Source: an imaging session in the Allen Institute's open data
# A mouse quits its task, and its visual cortex carries on

For 31 minutes this mouse reported changes in a stream of pictures. Then, within a few minutes, it gave up, and let the next 159 changes pass without a lick in time. It kept running for much of the remaining half hour, at about the same speed as before. That accident separates two things that usually come together: working at a task and moving.

Among 3,585 neurons in its primary visual cortex (V1), moving mattered far more. As long as the mouse ran, quitting changed mean activity during the pictures by about 1%. Running, compared with standing still, raised it by about 60%. The running effect was strongest in a thin band of cells about 200 µm deep. The same band had two other oddities. It signalled the picture three quarters as strongly after the screen went blank as while the picture was there, and its cells changed their picture preferences most over the hour.

## The circuit and the experiment

In V1, signals from the eye arrive through the thalamus mainly in layer 4 and pass up to layers 2 and 3. Layer 1, at the surface, holds a sparse set of inhibitory cells among axons from distant regions. Local inhibition and inputs related to arousal set how strongly the circuit responds.

The mouse was a six-month-old female whose neurons, excitatory and inhibitory alike, made a calcium indicator concentrated in the cell body. Eight planes, stacked from 39 to 270 µm deep under one patch 400 µm wide, were each imaged about 11 times a second. "Activity" below means firing as estimated from the calcium signal, including background firing. Ranges in brackets are 95% intervals within this session. Overall brightness wandered for unknown reasons and was 7% lower after quitting, which makes slow changes less certain than fast ones.

The mouse was at a late stage of training, head-fixed on a running disc. One of eight natural pictures, here called A to H, flashed for a quarter of a second, followed by half a second of grey. It repeated until another picture replaced it, and a prompt lick then earned water. No flashes were omitted. Five minutes of grey preceded the hour-long task, and more grey and a short film followed it.

While working, the mouse caught 101 of 122 changes, with a median delay of 0.43 seconds, and licked at 11% of the repeats that followed a pause in licking. Pictures excited 58% of the cells, from 37% at 78 µm to 78% at 270 µm. A similar rise with depth is known from gratings (O'Herron and colleagues, 2020). The population identified the picture on more than 99% of held-out flashes.

## 1. The change signal outlasts the mouse's interest

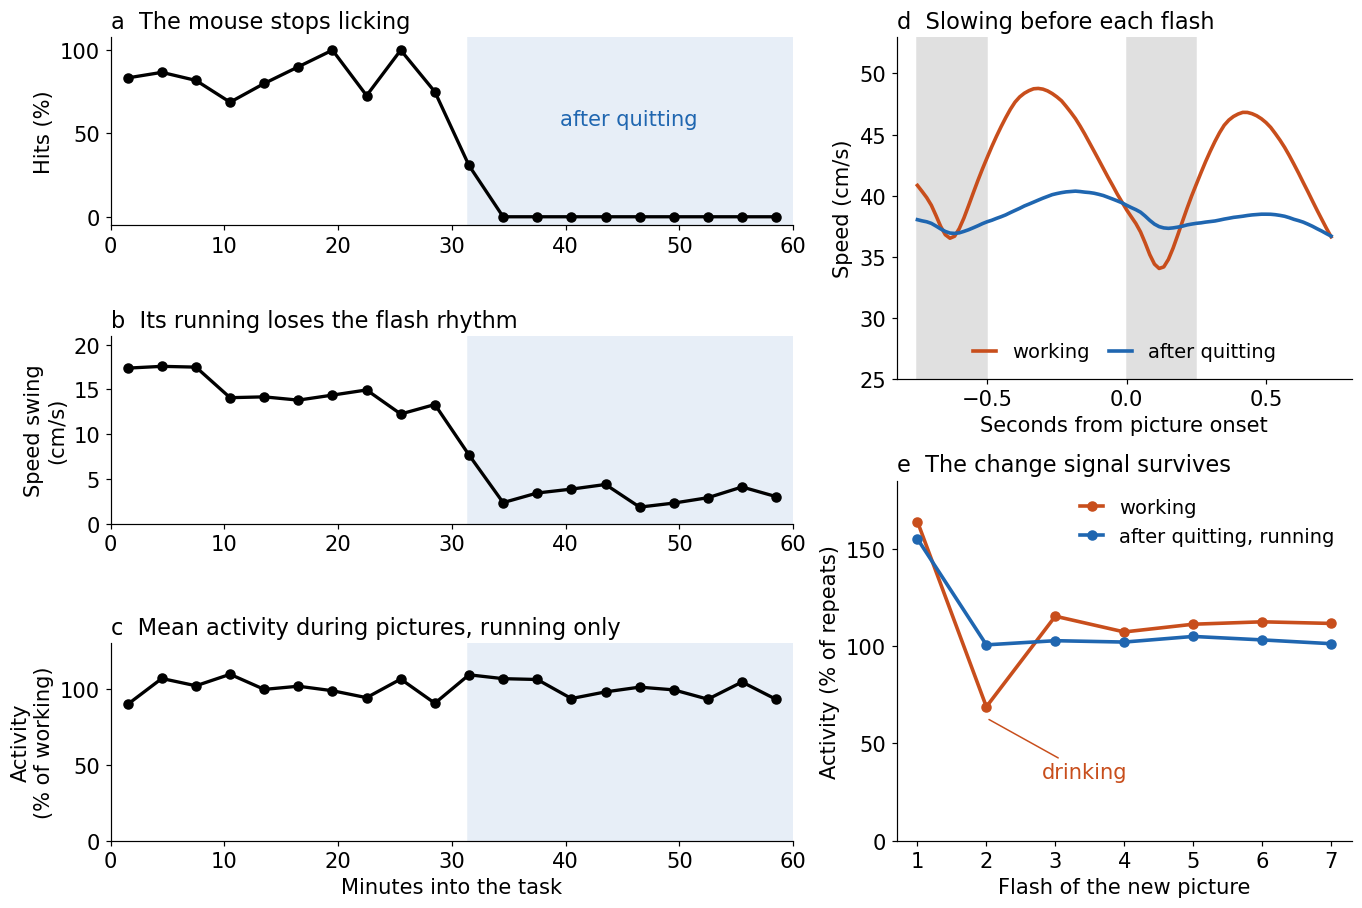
The working mouse ran in time with the screen (panels b and d; grey bars mark pictures). When not licking, it began to slow about 0.3 seconds before each flash and sped up again afterwards, a swing of 15 cm/s. Two thirds of the slowing was over before the picture appeared. That looks like anticipation, although with a fixed rhythm it could be a late reaction to the previous flash. When the mouse quit, the swing collapsed to 3 cm/s.

Mean activity in the cortex showed no comparable break. With the mouse running at about 40 cm/s both before and after quitting, activity during repeated pictures stood at 101% of its working level (96–107%). A new picture evoked 1.62 times the activity of a repeat while the mouse worked, and 1.56 times after it quit. In the quit mouse that excess was gone by the second flash, 0.75 seconds later (panel e).

Changes still reached the legs. After quitting, the running mouse braked by 9.9 cm/s at a change, against 2.4 cm/s at a repeat. It was still detecting changes, and had probably just had enough water.

Not everything held steady. The jump in fluorescence from grey to picture was 26% smaller in the second half, partly because fluorescence in the gaps rose. This decline was well under way before the mouse quit. The pattern across cells also drifted, and took a small extra step at quitting. Individual cells differed about twice as much between the ten minutes on either side of it as between other neighbouring stretches, though less than half as much as between running and standing. Rewards had a brief effect too: on the flash after a hit, as the mouse slowed and drank, activity fell to about 60% of normal.

The likely source of the change signal is adaptation. On this account, synapses carrying the repeated picture weaken, and a new picture arrives through rested ones. A model built on this idea captures much of the neural response and mouse behaviour in this task (Hu and colleagues, 2021). Such a mechanism needs no motivation, which fits its survival here.

## 2. The cortex recognises a picture that the mouse misses

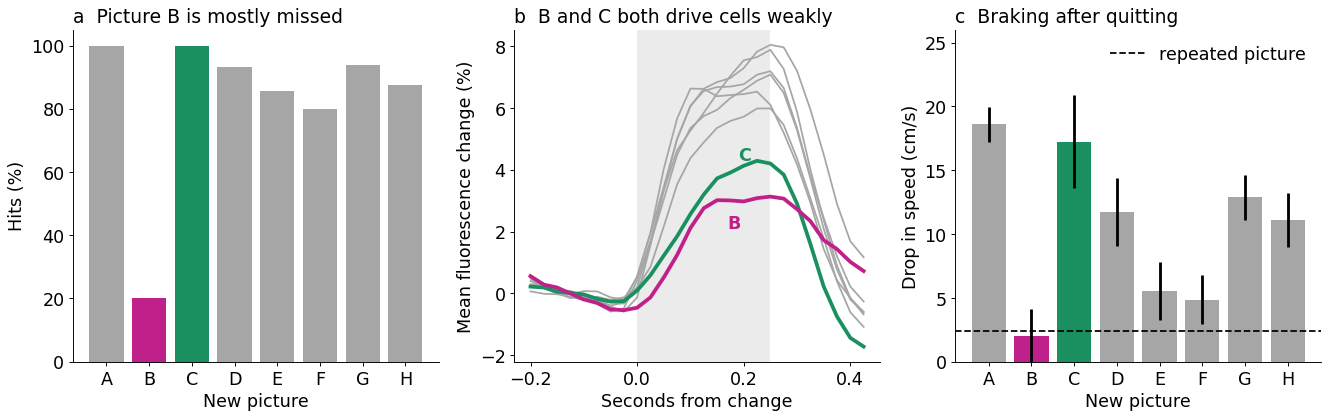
The working mouse caught only 3 of 15 changes to picture B, against 98 of 107 changes to the others. The failure ran one way, since it caught all 15 changes away from B. It also persisted after quitting. A change to B then slowed the mouse by 2.0 cm/s, no more than a repeat did, while the other pictures averaged 11.2 cm/s.

The cells had the information. Their pattern of activity identified B on all 12 missed changes. But B drove them weakly, raising mean fluorescence by 2.7% at a change, against 6.3% for the six strong pictures. Total activity at a change to B was only about 13% above that at an ordinary repeat of a strong picture. A downstream circuit that waits for a surge of activity would overlook B's arrival and easily notice its departure. Adaptation models predict one-way errors of this kind (Hu and colleagues, 2021).

Picture C spoils the simplest version of this account. It drove these cells about as weakly, by 3.4%, yet the mouse caught it 15 times out of 15, and caught only 8 of 12 changes from C to a strong picture. Timing may distinguish the two. In the first 125 ms, a window chosen after the fact, the population ranked a change to B above a repeat of B in 79% of comparisons, against 93% for C and 96–100% for the rest. Over the whole flash B caught up, reaching about 97%. One guess is that the decision rests on the earliest change signal, although even this early the cells identified B on all 12 misses. Another is that C has strong features in a part of the screen that this small patch does not see.

## 3. Running doubles activity in one thin band

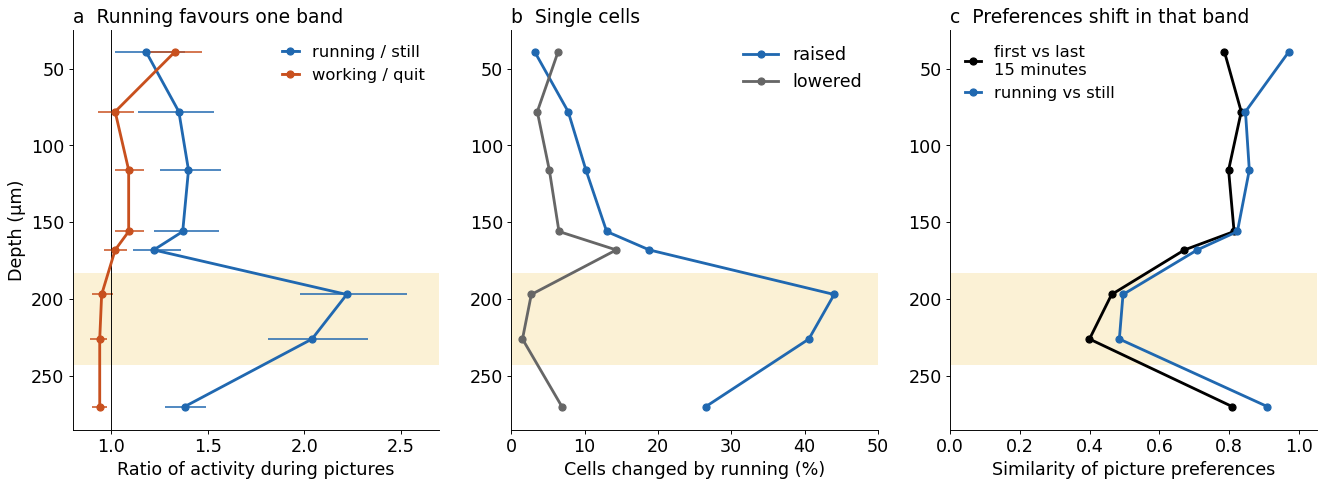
After quitting, the mouse alternated between running and standing, which exposed the effect of movement and the arousal that comes with it. Running multiplied activity during pictures by 1.3 at 78–168 µm and by 1.4 at 270 µm. In the two planes between them, at 197 and 226 µm, the factor was 2.1 (about 1.9–2.5). The upper edge was sharp, with a factor of 1.2 at 168 µm and 2.2 only one plane deeper.

Cells in the band mostly moved in one direction. Running raised 42% of them and lowered 2%. At 78–168 µm it raised 13% and lowered 7.5%, where chance would give well under 1%. Each cell's response to running was a stable trait, correlating at 0.89 between two separate stretches of the session. Across the population, fluorescence began to rise about 0.3 seconds before a run got under way, which suggests an internal signal that accompanies the decision to move.

Dull explanations account for the band poorly. It stood out among equally active cells, and its cell bodies brightened about twice as much as the tissue around them. Brain movement should affect the signal whatever the screen shows, yet the boost needed something to look at. Averaged over all moments, it was 1.6-fold during the task, 1.7-fold during the film and absent on plain grey, although the mouse stood still for only 32 seconds of grey. Part of the factor reflects suppression at rest: in the standing mouse, pictures pushed the band's activity about 30% below its level in the gaps. The part of the response that distinguishes between pictures also grew most in the band, 2.6-fold against 1.5- to 1.6-fold above and below, though in fluorescence the contrast was milder, 1.8 against 1.4–1.5.

Running is known to boost excitatory cells during visual stimulation and much less in darkness (Pakan and colleagues, 2016). That study found layers 2/3 and 4 similar, so a sharp band is unexpected. My guess is that the band is layer 4, passing on a thalamic input that grows during running. Its planes held the most cells, nearly 590 each. The plane below held 362 larger ones, 12.3 µm across against about 10.5, as one would expect on entering layer 5. The recorded depths would ordinarily put the band in lower layer 2/3, but they are approximate, and the same planes are also logged as 240 and 280 µm. No marker confirms its identity.

## 4. The same band changes its preferences most

The band's cells also changed which pictures they favoured (panel c above). On a scale where 1 means identical preferences in fluorescence, after allowing for noise, the first and last quarter hours of the task scored 0.43 in the band. They scored 0.79 above it and 0.81 below it, with the mouse running in every case. Strongly responding cells lift the upper score, which fell to 0.64, against 0.40 in the band, when cells were put on a common scale. Among selective cells, a third in the band kept the same best picture, against about half elsewhere.

The shift was progressive and slowed with time. Successive quarter hours in the band scored 0.81, 0.85 and 0.97, with no special jump at quitting. Running and standing rearranged preferences in the same place, scoring 0.49 in the band against 0.81 above and 0.91 below. Focus drift is an unlikely cause. One of the band's planes moved by 3 µm and the other by less than 1 µm, yet preferences shifted about equally in both.

This need not be plasticity. In the classic account, cells close to the thalamic input care exactly where light and dark edges fall, while later cells pool over position. A small shift of gaze, or a change in pupil size, could therefore alter the first group's responses more than the second's, and could also contribute to the running effect. No eye measurements were available, so this remains a guess. Whatever the cause, the whole population stayed readable: patterns from the first ten minutes identified 96% of pictures in the last ten.

## 5. The grey gaps carry a second code for the picture

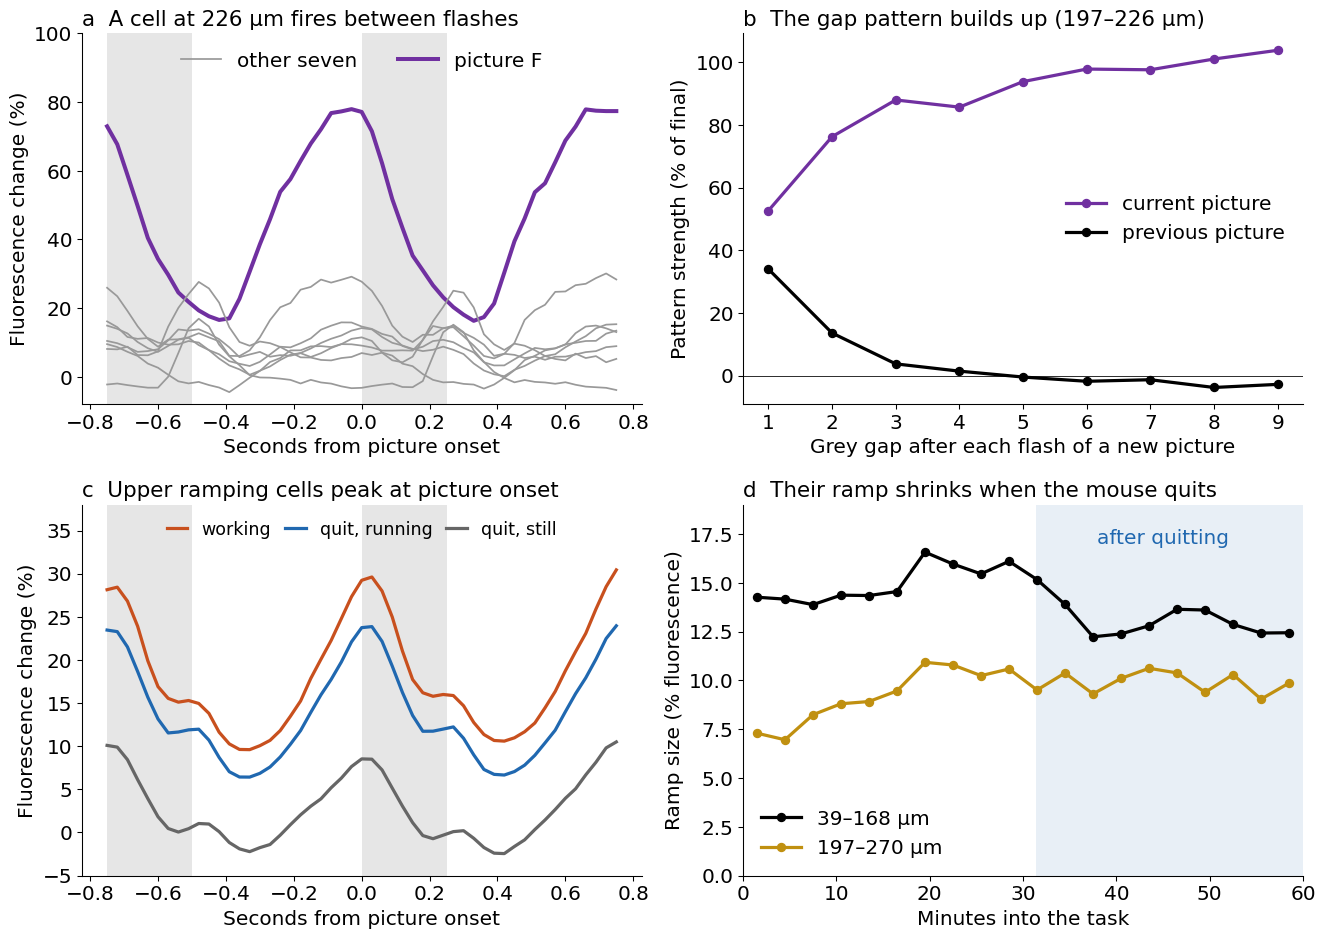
Between 0.3 and 0.5 seconds after a picture vanished, the fluorescence of 54% of all cells still distinguished which one it had been. The population identified it in 98–100% of gaps, whether the mouse was working, running idly or standing. Allowing for running speed and for light from surrounding tissue left the share of selective cells essentially unchanged.

Calcium signals fade slowly, and that explains some of this. In estimated firing, which removes the fade, 35% of cells were selective, and the population identified about 95% of gaps during running and 80% during standing. Nor can fading explain cells whose signal climbs during the gap after a particular picture. The striking example in panel a rises after picture F and falls each time F returns. Picture-specific rises occurred in 17% of cells at 197–270 µm and 3% at 78–168 µm. With the slow fade removed, the pattern across cells in the gap was unrelated to the pattern during the picture, with a correlation near zero. Below layer 1, the gap code was strongest, relative to the picture code, in the band. There it reached 76% of the strength seen during the picture, against 39% above and 31% below.

The gap pattern also had a history (panel b). In the band's fluorescence it reached 53% of its final strength after one flash of a new picture, 76% after two and 88% after three. Meanwhile the old picture's pattern lingered at 34%, 14% and 4%. Estimated firing showed the same trends more weakly.

These properties suggest an afterimage, or a rebound from inhibition, more than a deliberately held memory. Adaptation in the retina or thalamus would make uniform grey act as a faint negative of the picture. That negative would drive different cells, build with repetition and persist when the mouse stopped caring. The session does not locate the source, and it does not show that the mouse uses this trace. It does show that V1 is far from blank between flashes.

## 6. A few cells ramp towards each flash

In the upper five planes, 74 cells, or 3.6%, climbed steadily through the gap, peaked as the next picture arrived and then fell (panel c). The typical one did so for seven of the eight pictures. These cells were unusually sensitive to movement. Running raised the gap activity of 51% of them, against 6% of their neighbours. Another 122 cells, or 8%, ramped in the three deeper planes.

The upper ones resemble VIP cells, inhibitory neurons that mainly inhibit other inhibitory neurons. VIP cells are known to ramp between familiar pictures in this task (Garrett and colleagues, 2020) and to favour weak stimuli during running (Millman and colleagues, 2020). The cells here were likewise about a third more active, by fluorescence, between flashes of the two weak pictures. Their identity is nonetheless an inference from how they behave.

It is tempting to see the ramp as the clock behind the mouse's rhythmic slowing, but the evidence is against a tight link. When the running rhythm lost about 80% of its size, the upper ramp lost only 13% (4–22%), or a quarter in cells picked during work alone, and the deeper ramping cells lost nothing (panel d). The ramp continued at about 60% of its running size when the mouse stood still. The upper ramping cells were also active during the long grey period before the task, when there were no flashes to time. Most simply, each picture suppresses them and the ramp is their recovery.

## 7. Layer 1 runs against the rest

The 94 cells at 39 µm, presumably mostly inhibitory, were the one group whose activity differed about as much between work and quitting as between running and standing. Their activity during pictures was 1.33 times higher while the mouse worked (1.20–1.47). In every other plane that ratio lay between 0.94 and 1.09. Running gave them a factor of 1.18. About 70% of the cells were less active after quitting, but the fall could not be told from a gradual slide over the hour. Their activity in the gaps did step down at quitting, by about 30%, mostly through five cells.

They also reversed the ranking of the pictures. They were 1.8 times as active during repeats of B and C as during the other six, while the deeper groups were 14–25% less active for those two. The difference was already there in the grey before each flash. Five cells supplied two thirds of it, and the typical cell's factor was 1.3. The group also marked changes most sharply, with about three times the activity of a repeat.

One guess is that a few of these cells combine long-range input about the animal's goals with inhibition from the circuit below, so that they are most active when the mouse is attentive and the local picture is weak. The mouse quit only once, however, so lost motivation cannot be separated from elapsed time or satiety.

## What this patch of cortex does

In this one mouse, V1 reported which picture was present, which had just gone and whether it was new, even when the animal no longer worked for reward. The strength of that report followed running, most of all in one narrow band. Quitting came with smaller changes: a modest shift in the pattern across cells, and less activity in some surface and ramping cells. The decision to stop answering was most likely made elsewhere in the brain.

